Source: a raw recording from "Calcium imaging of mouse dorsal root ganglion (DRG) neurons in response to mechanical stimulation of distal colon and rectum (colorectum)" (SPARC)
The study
The authors image whole DRGs ex vivo, still connected to the distal colon and rectum (colorectum), to characterize how colorectal afferents respond to mechanical and chemical stimuli and where their cell bodies lie.

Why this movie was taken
It is one of many recordings across ganglia, mice and stimuli, not chosen for what it shows. It films the L2 DRG of a 25.8-week male in the zymosan group. VGLUT2 sensory neurons express GCaMP6f (brighter when calcium rises); only a small share of a ganglion's neurons serve the colon. The stimulus, read from the file name, is fluid flow along the colorectal lining (mucosal shear); onset times are not recorded. Top: widefield fluorescence, reduced in size. Bottom: the same field, aligned, showing each spot's rise over its baseline relative to its surroundings (black none, white 4%), lightly smoothed in space and time. It hides field-wide changes; focus shifts, movement or drifting debris can light it up, and rings or crescents during shifts are probably dust. 175 frames, 0 to 34.8 s, one kept in 12, so brief events can be missed. Scale not recorded.

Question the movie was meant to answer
Does calcium change in any neurons of this ganglion during the recording, and if so where and when?

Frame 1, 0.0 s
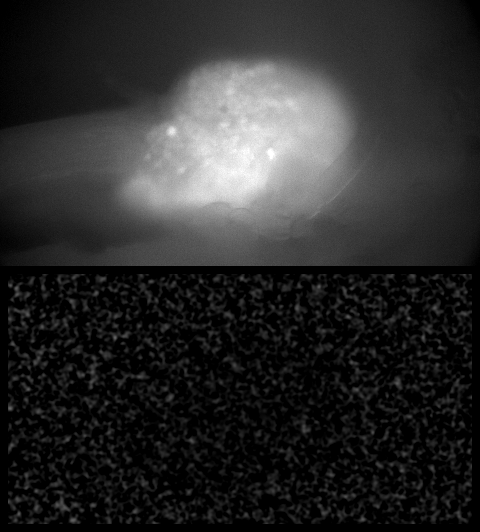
This L2 ganglion holds the cell bodies of sensory neurons, each sending one axon branch to peripheral tissue and another to the spinal cord; the striated trunk leaving one end is the nerve or root carrying such axons. At most a few of these neurons probably end in the colorectum: tracing in mice places most distal-colon neurons in L6, with fewer in S1 and T13-L1 [PMC11263295]. When flow shears the mucosa, mechanosensitive channels in their endings, or signals from the epithelium, can depolarize them. If spikes travel back to the soma, voltage-gated channels admit calcium and GCaMP6f brightens within a fraction of a second, then fades over a fraction of a second after single spikes, or longer after a burst. Zymosan, a yeast-wall irritant, causes colorectal hypersensitivity in mice in other work [PMC3477568], so the test is whether any somata here answer flow, though this recording alone cannot show sensitization.

For now the ganglion appears at rest. Many somata glow faintly through the haze of out-of-focus cells, and two stand out, one near the nerve end and one deeper in the body of the ganglion. Neither shows a rise over baseline, although the deeper one is saturated at its core, so only its rim could report a further rise. Their brightness therefore probably reflects strong GCaMP6f expression, a superficial position or high resting calcium, possibly from dissection injury, rather than a response.

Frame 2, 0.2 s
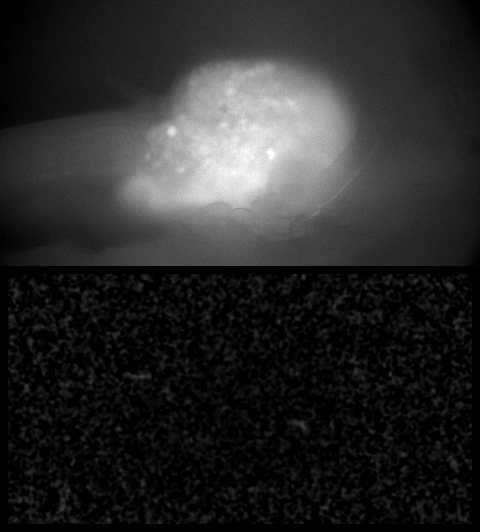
The ganglion still appears at rest, with no convincing calcium rise in any soma over this fifth of a second. GCaMP6f can begin brightening within this interval if a neuron fires, yet the two brightest cells hold steady and neither gains a matching spot on the map. This fits their brightness being a resting property, though it does not show why.

Two very faint patches barely clear the noise. One is a thin streak where the upper edge of the nerve meets the ganglion; it was already faintly present at the start and is too narrow and straight for a soma, so slight tissue movement or debris is more likely than axonal calcium. The other is a diffuse smudge beyond the deeper bright neuron, with no distinct cell beneath it. It would have to grow into a compact, soma-sized rise to count as activity. With onset unrecorded, this quiet may simply precede the flow.

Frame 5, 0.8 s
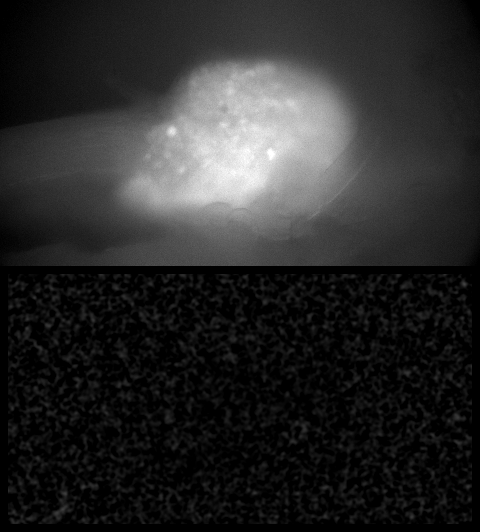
The ganglion stays close to rest through 0.8 s: no resolved soma shows a compact calcium rise, and neither bright neuron gains a spot on the map.

The two faint patches part ways. The streak at the nerve–ganglion junction is lost in the noise by about 0.6 s, so axonal calcium remains unlikely there. The smudge beyond the deeper bright neuron weakens only a little, bends into an arc and then a partial ring, and is still present at 0.8 s. A neuron below focus that was active just before the recording began could leave such a fading trace, because GCaMP6f fills the cytoplasm more than the nucleus. However, the arc is wider than the bright somata, no distinct cell lies beneath it, and dust or a drifting particle can also make a crescent. It is a weak candidate. Either the flow has not begun, or it has not yet driven clear firing in the somata in view.

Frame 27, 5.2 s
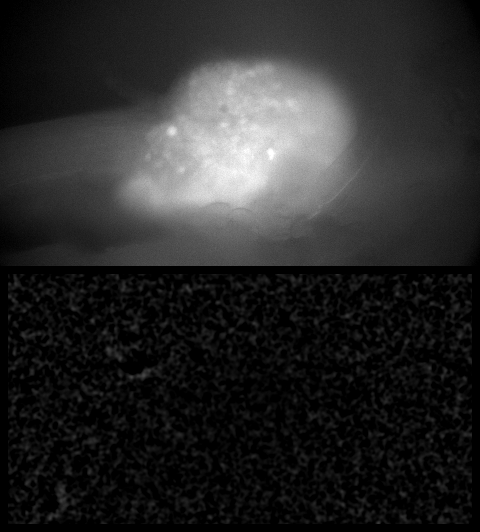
No resolved neuron in the ganglion shows a convincing calcium rise through 5.2 s, and neither bright soma gains a spot on the map. The smudge beyond the deeper bright neuron persists to about 1.4 s and is lost by 1.6 s. That fade over more than a second would suit calcium clearance in a neuron below focus, but its onset was not filmed, so it stays a weak candidate. A very faint smudge near the ganglion's upper margin on the nerve side, around 3–4 s, barely clears the noise and never tightens into a soma-sized rise.

The clearest change is at the upper edge of the nerve, where it joins the ganglion. The earlier streak is strong there at about 3.0 s, is lost by 3.8 s, and reappears at 5.2 s as a thin crescent bordering a dark patch. Axonal calcium should brighten along fibres without a paired loss beside it, so this pattern supports the earlier reading of slight movement of the tissue edge or debris. A weak patch below the nerve persists outside the ganglion and probably has a similar cause.

The movement might come from bath flow or a tug from the attached colon, but it does not establish that the shear stimulus has begun.

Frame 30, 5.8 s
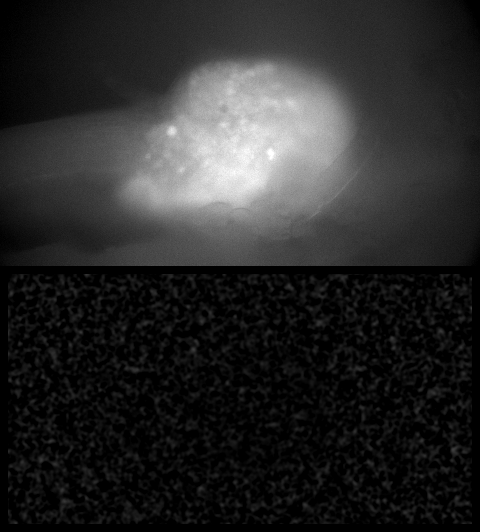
The sensory neurons remain quiet through 5.8 s. Neither bright soma gains a spot on the map, and no other cell shows a compact rise that outlasts the noise.

The crescent at the upper nerve–ganglion junction lengthens slightly by 5.4 s around its rounded dark patch, then both are nearly gone at 5.6 s, leaving only a thin streak barely above noise at 5.8 s. Axonal GCaMP6f could dim this fast after a very small transient, but calcium would not erase a dark patch beside it at the same moment. The joint disappearance, with the ganglion's outline unchanged, now favours a particle drifting past over movement of the tissue edge. The weak patch below the nerve, outside the ganglion, also fades by 5.8 s and is probably not neural either.

If flow has begun, it has not yet produced a detectable somatic response here, though brief or deep events could be missed.

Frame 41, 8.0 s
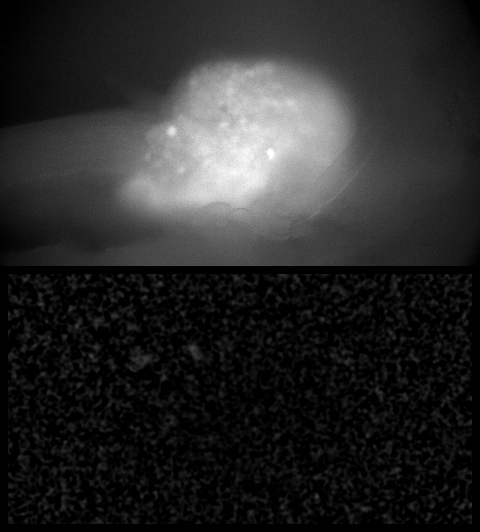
The ganglion still gives no clear response to flow: the two bright somata hold their level through 8.0 s without a matching rise. The only change is a pair of weak patches on the nerve-facing shoulder. One, just inside the ganglion's upper margin, is faintly visible at 6.6–6.8 s, lost at 7.2 s and back from 7.6 s, slightly stronger and more compact by 8.0 s. It lies about where the smudge was seen at 3–4 s. The other, in the notch above the nerve–ganglion junction, shows at 6.8 s and again at 8.0 s.

The inner patch could be a small calcium rise in a neuron below focus, its light spread by overlying tissue. However, no distinct soma lies beneath it, and its partner appears with it over the margin, where somata are not evident. Slight movement of this edge or drifting debris is therefore likelier. A neural rise should persist or decay smoothly in one cell-sized spot.

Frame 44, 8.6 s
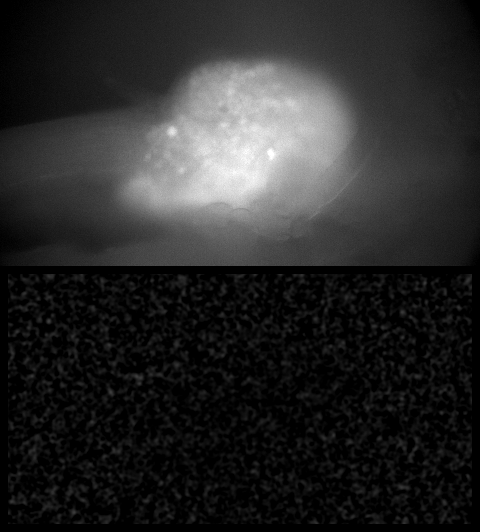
The ganglion's neurons still show no calcium response through 8.6 s. Both bright somata hold their level without a matching rise, and no other cell-sized spot emerges.

The inner patch on the nerve-facing shoulder fails the test set in the last note: it is lost in the noise by 8.2 s rather than persisting or decaying smoothly, while its partner over the notch leaves only a trace and then goes too. A barely detectable GCaMP6f transient could sink below noise this quickly, but the near-simultaneous loss of both patches, one beyond the evident somata, favours slight movement or debris.

A small patch below the nerve, outside the ganglion, appears at 8.2–8.4 s and is gone by 8.6 s. The thin streak at the upper nerve–ganglion junction returns weakly at 8.4 s and fades. Neither lies on a soma, so neither suggests that sensory neurons are firing. Whether flow has begun remains unknown.

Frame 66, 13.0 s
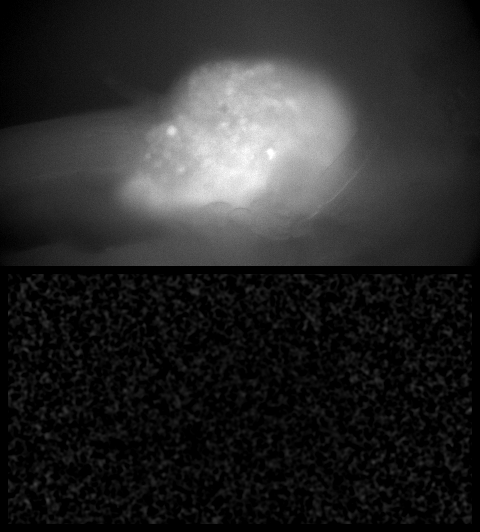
The ganglion's sensory neurons stay quiet from 8.6 to 13.0 s. Neither bright soma gains a matching rise, and neither patch on the nerve-facing shoulder returns as a distinct spot. This further weakens the idea of a hidden neuron responding there, although a cell firing only intermittently could look the same.

The thin streak on the nerve's upper edge at the ganglion junction returns weakly at 10.0 s, is lost by 10.8 s and shows faintly again at 12.2 s. Its repeated return to the same boundary now makes small movements of the tissue edge at least as likely as the passing particle favoured at 5.8 s. The sharpest spot on the map, a pinpoint at 9.6–10.0 s beyond the ganglion's upper margin, comes from a flash far smaller than a cell and confined to one frame at 9.8 s, so it is a camera event and not calcium.

If flow is already under way, either no colorectal neuron in view is firing enough to raise somatic calcium detectably, or any response was too brief or too deep to see.

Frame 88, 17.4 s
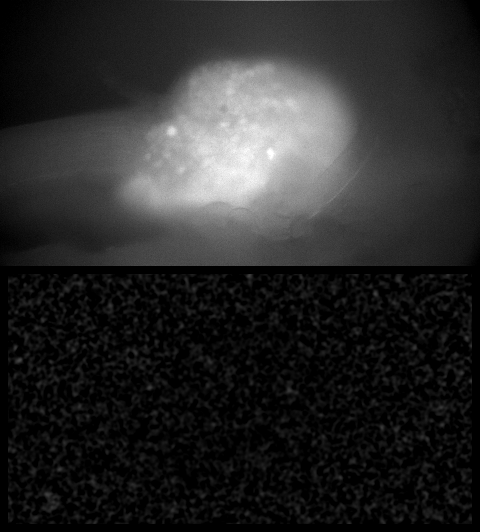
One spot inside the ganglion brightens briefly in the way a firing neuron might, between 16.6 and 17.6 s. Deeper in the ganglion, on the side of the deeper bright neuron away from the folded lower border, a compact patch about as large as a soma rises within about 0.4 s, peaks at 17.0 s at a little over 1%, and is already fading at 17.4 s. It stays in place and has no dark partner, and the ganglion does not shift at that moment. This pace suits a small GCaMP6f transient from one or a few spikes in a neuron below focus. Against it, no distinct soma lies beneath, it occurs once, and it falls short of the 3% rise within 200 ms used in similar recordings to score a response [PMC6513768]. It is a weak candidate, and nothing ties it to flow.

Neither bright soma gains a matching rise from 13.0 to 17.4 s. The pair on the nerve-facing shoulder returns briefly at 15.0–15.2 s, one patch just inside the upper margin and one in the notch above the nerve, and both are lost by 16.0 s. Their joint coming and going again fits slight local movement or debris better than a neuron. The weak patch below the nerve, outside the ganglion, returns too.

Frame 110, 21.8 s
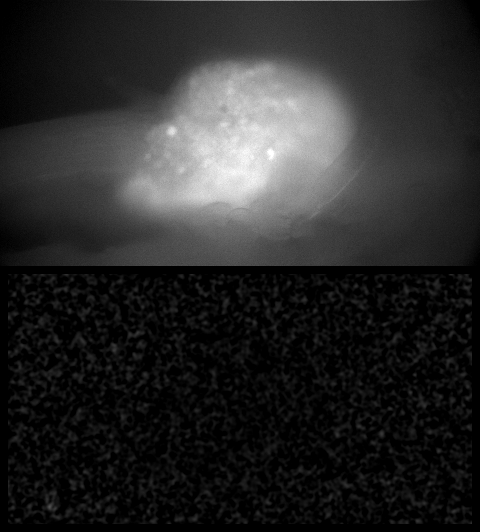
The compact spot deeper in the ganglion finishes fading by about 17.8 s, and no other sensory neuron shows a detectable calcium response up to 21.8 s. The smooth fall over roughly half a second after its peak suits a small GCaMP6f transient better than a noise flicker, but it does not recur, so it remains a weak candidate. Neither bright soma gains a matching rise.

The nerve's upper edge changes only weakly. A streak shows near the ganglion junction at 18.8 s, is lost by 19.6 s, then returns slightly farther from the ganglion at 20.4–21.4 s and is gone by 21.8 s. Axons firing together could brighten briefly, but this signal hugs or lies just outside the margin and is barely above noise, so slight edge movement or debris remains likelier. The folds and thin filament along the ganglion's lower border hold their outline.

Any flow under way has not produced a sustained somatic rise in view, although sparse, weak or deep responses could be missed.

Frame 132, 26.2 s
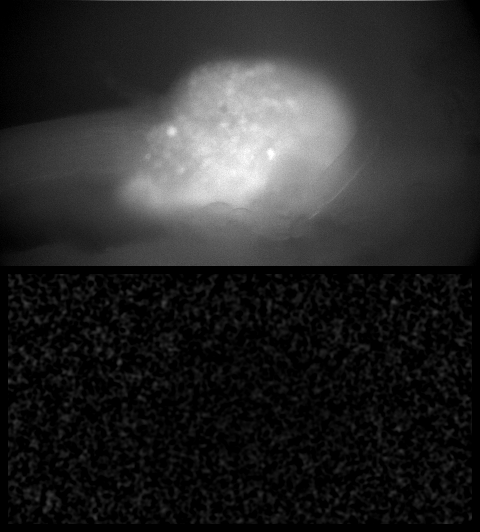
The ganglion's sensory neurons show no convincing calcium response from 21.8 to 26.2 s. Both bright somata hold their level, and neither gains a spot on the map.

The inner patch on the nerve-facing shoulder returns faintly at 23.2 s and is lost by 24.0 s. Its partner over the notch is not clear this time, so their pairing is weaker evidence against a hidden neuron than earlier notes implied. However, no distinct soma lies beneath the patch, and a thin crescent appears at the upper nerve–ganglion junction at the same moment. By 24.0 s the crescent has given way to a faint patch just beyond the nerve's edge. Drifting debris or slight edge movement explains this better than axonal firing, which should brighten the fibres themselves.

The weak patch below the nerve also comes and goes, outside the ganglion. Any flow under way still produces no sustained somatic rise in view, which may simply mean that few or none of these cells serve the stimulated mucosa.

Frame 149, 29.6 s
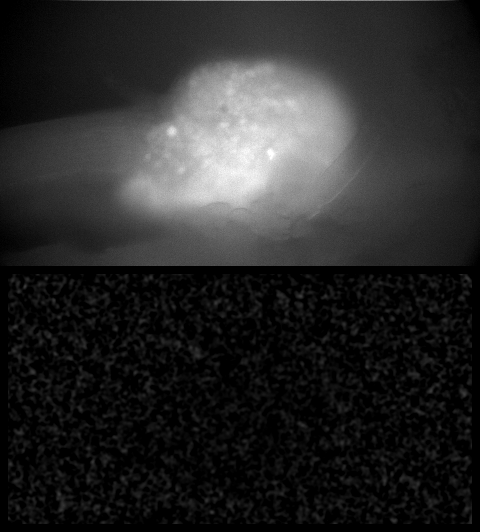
The ganglion's sensory neurons still show no convincing calcium response from 26.2 to 29.6 s. Both bright somata hold their level without a matching rise.

The clearest change, at 27.4 s, is a weak patch in the notch between nerve and ganglion, flanked by darker areas. By 28.0 s a fainter patch lies farther out above the nerve, while a thin crescent marks the junction, strongest beside a dark patch at 28.4 s and nearly gone by 29.0 s. Calcium would stay within a soma or its fibres, whereas a signal displaced beyond the tissue with paired losses points to something moving, probably debris or a loose strand.

The inner patch on the nerve-facing shoulder is barely visible again at 29.6 s, this time without a clear partner in the notch. A weakly active neuron below focus therefore remains possible, though the patch hardly exceeds noise. Nothing here shows that colorectal afferents in view are answering flow.

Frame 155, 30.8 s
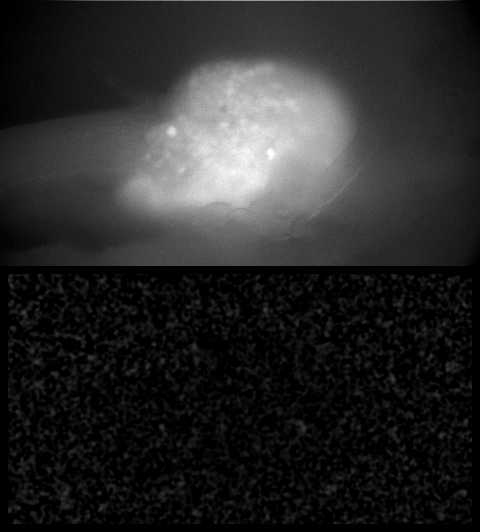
The ganglion's sensory neurons still give no convincing calcium response through 30.8 s, and neither bright soma gains a matching rise.

The inner patch on the nerve-facing shoulder strengthens at 29.8–30.0 s, weakens by 30.2 s, and returns weakly at 30.6 s beside a dark patch on its deeper side before fading again by 30.8 s. A neuron below focus firing twice could brighten twice. However, somatic GCaMP6f usually decays more gradually than this first loss, and calcium would not produce a paired dimming next to the cell. The dark partner therefore weakens the hidden-neuron reading left open at 29.6 s and favours slight edge movement or debris.

The smudge beyond the deeper bright neuron is back, in the place where one faded over the first 1.4 s. It is very weak through 29.6–30.6 s and clearer, again as an arc, at 30.8 s. A return to one spot inside the ganglion makes a fixed source, such as a neuron below focus, more plausible than random noise, but it has no distinct soma beneath it and a fixed speck could also recur. A colorectal response to flow remains undetected.

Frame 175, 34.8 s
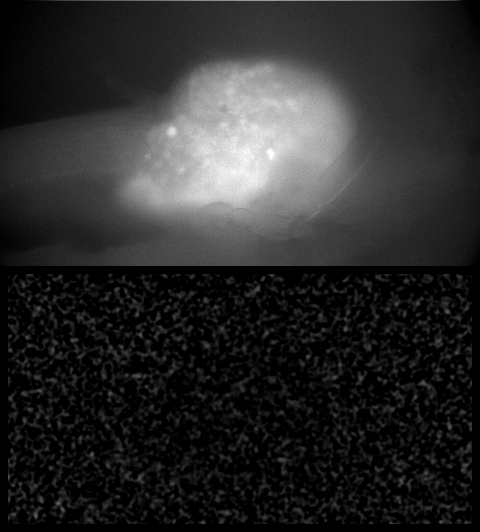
The smudge beyond the deeper bright neuron gives the longest calcium-like change of the recording, though still not a convincing response to flow. It rises from 30.8 s to a plateau at 31.0–31.6 s, about 1% at its brightest, falls to about half by 32.2–32.4 s, and fades into the noise between about 33 and 33.8 s. A quick rise and a decay over more than a second suit a GCaMP6f transient in a neuron below focus, perhaps a short burst, and it stands well clear of the noise when its whole area is considered. The ganglion does not shift at that moment. However, it is an arc wider than the bright somata with no distinct cell beneath it, so a speck or a moving out-of-focus strand is not excluded.

Neither bright soma gains a matching rise to 34.8 s. The inner shoulder patch still flickers, at 31.4 and 32.8 s, and the streak on the nerve's upper edge returns at 34.8 s, again favouring edge movement or debris. The coarser grain at the end extends beyond the tissue, so it is not neural.

Overall, no resolved soma responds. The compact spot at 17.0 s and this smudge remain two weak candidates for neurons below focus; few or no neurons in view may serve the sheared mucosa.

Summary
DRG neurons carry signals from peripheral tissue to the spinal cord. If mucosal flow excites colorectal endings, spikes that invade the soma open voltage-gated calcium channels, and GCaMP6f brightens quickly, then fades over a fraction of a second after single spikes, or longer after a burst.

This L2 ganglion stayed nearly quiet from 0 to 34.8 s. No resolved soma gained a rise; of its two brightest somata one held steady, and the other is saturated at its core, with only its rim shown to be steady. Two spots inside the tissue did change in a calcium-like way. A compact, soma-sized patch rose from 16.6 s, peaked at 17.0 s at a little over 1% and was gone by about 17.8 s. An arc-shaped smudge beyond the deeper bright neuron was present at the start until 1.4 s, and again from 30.8 s to about 33 s, peaking near 31.2 s at about 1%. Weak signals also came and went at the upper nerve–ganglion junction (notably 3.0–5.6 s and 27.4–29.0 s), on the nerve-facing shoulder and below the nerve. Many lay outside the ganglion or beside dark patches, and the junction and shoulder also flicker in a recording of this ganglion made for probable colorectal distension, so local movement, debris or dust probably caused most of them.

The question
The movie answers partly. No resolved neuron shows a convincing calcium rise at any time. Two unresolved places are weak candidates: the compact spot at 16.6–17.6 s and the smudge at 0–1.4 s and 30.8–33 s. Neither reaches the 3% rise within 200 ms used to score responses in similar recordings [PMC6513768], and neither has a distinct soma beneath it. For comparison, in another mouse's L2 ganglion under the same kind of stimulus, one soma-sized spot rises by nearly 4% and decays over about two seconds; nothing that large happens here. A soma-sized rise of 3% lasting about half a second would have stood out at the places tested.

Briefer, weaker or deeper responses could be missed, and a field-wide rise would be hidden. Few colorectal neurons are expected: tracing in mice finds distal-colon neurons mostly in L6, fewer in S1 and T13–L1 [PMC11263295]. Without a flow onset time, the movie cannot show that these neurons are insensitive to shear, or that either candidate was evoked.

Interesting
1. Two somata are far brighter than their neighbours. They may express more GCaMP6f, lie nearer the surface, or hold high resting calcium after injury. One is measurably steady; saturation hides the other's core. A calcium-independent co-label, a viability dye, lower exposure and a depolarizing high-potassium challenge would help separate these.

2. The ganglion shows very little spontaneous firing, although the mouse belongs to the zymosan group. Any sensitization may be confined to a few colorectal neurons, sit mainly in other ganglia, or appear only on stimulation. I am moderately sure of the quiet, but not of its meaning. Retrograde labelling from the colon, longer recordings and control mice would test this, with high potassium confirming that the somata can respond.

3. The spot at 17.0 s is compact and brief, as one or a few spikes would make it; the smudge is longer and recurs in one place, as an occasionally bursting neuron would. Neither coincides with a shift of the ganglion, and neither appears in the recording of this ganglion made for probable distension. If real they could be mucosal afferents, which answer shear but not distension [PMC6513768], but neurons unrelated to the colon or passing specks fit as well, and the smudge's arc shape also suits dust. My confidence is low. Full-rate traces, confocal or two-photon imaging of that depth, and repeated timed flow would test it, with spike block by tetrodotoxin or lidocaine.

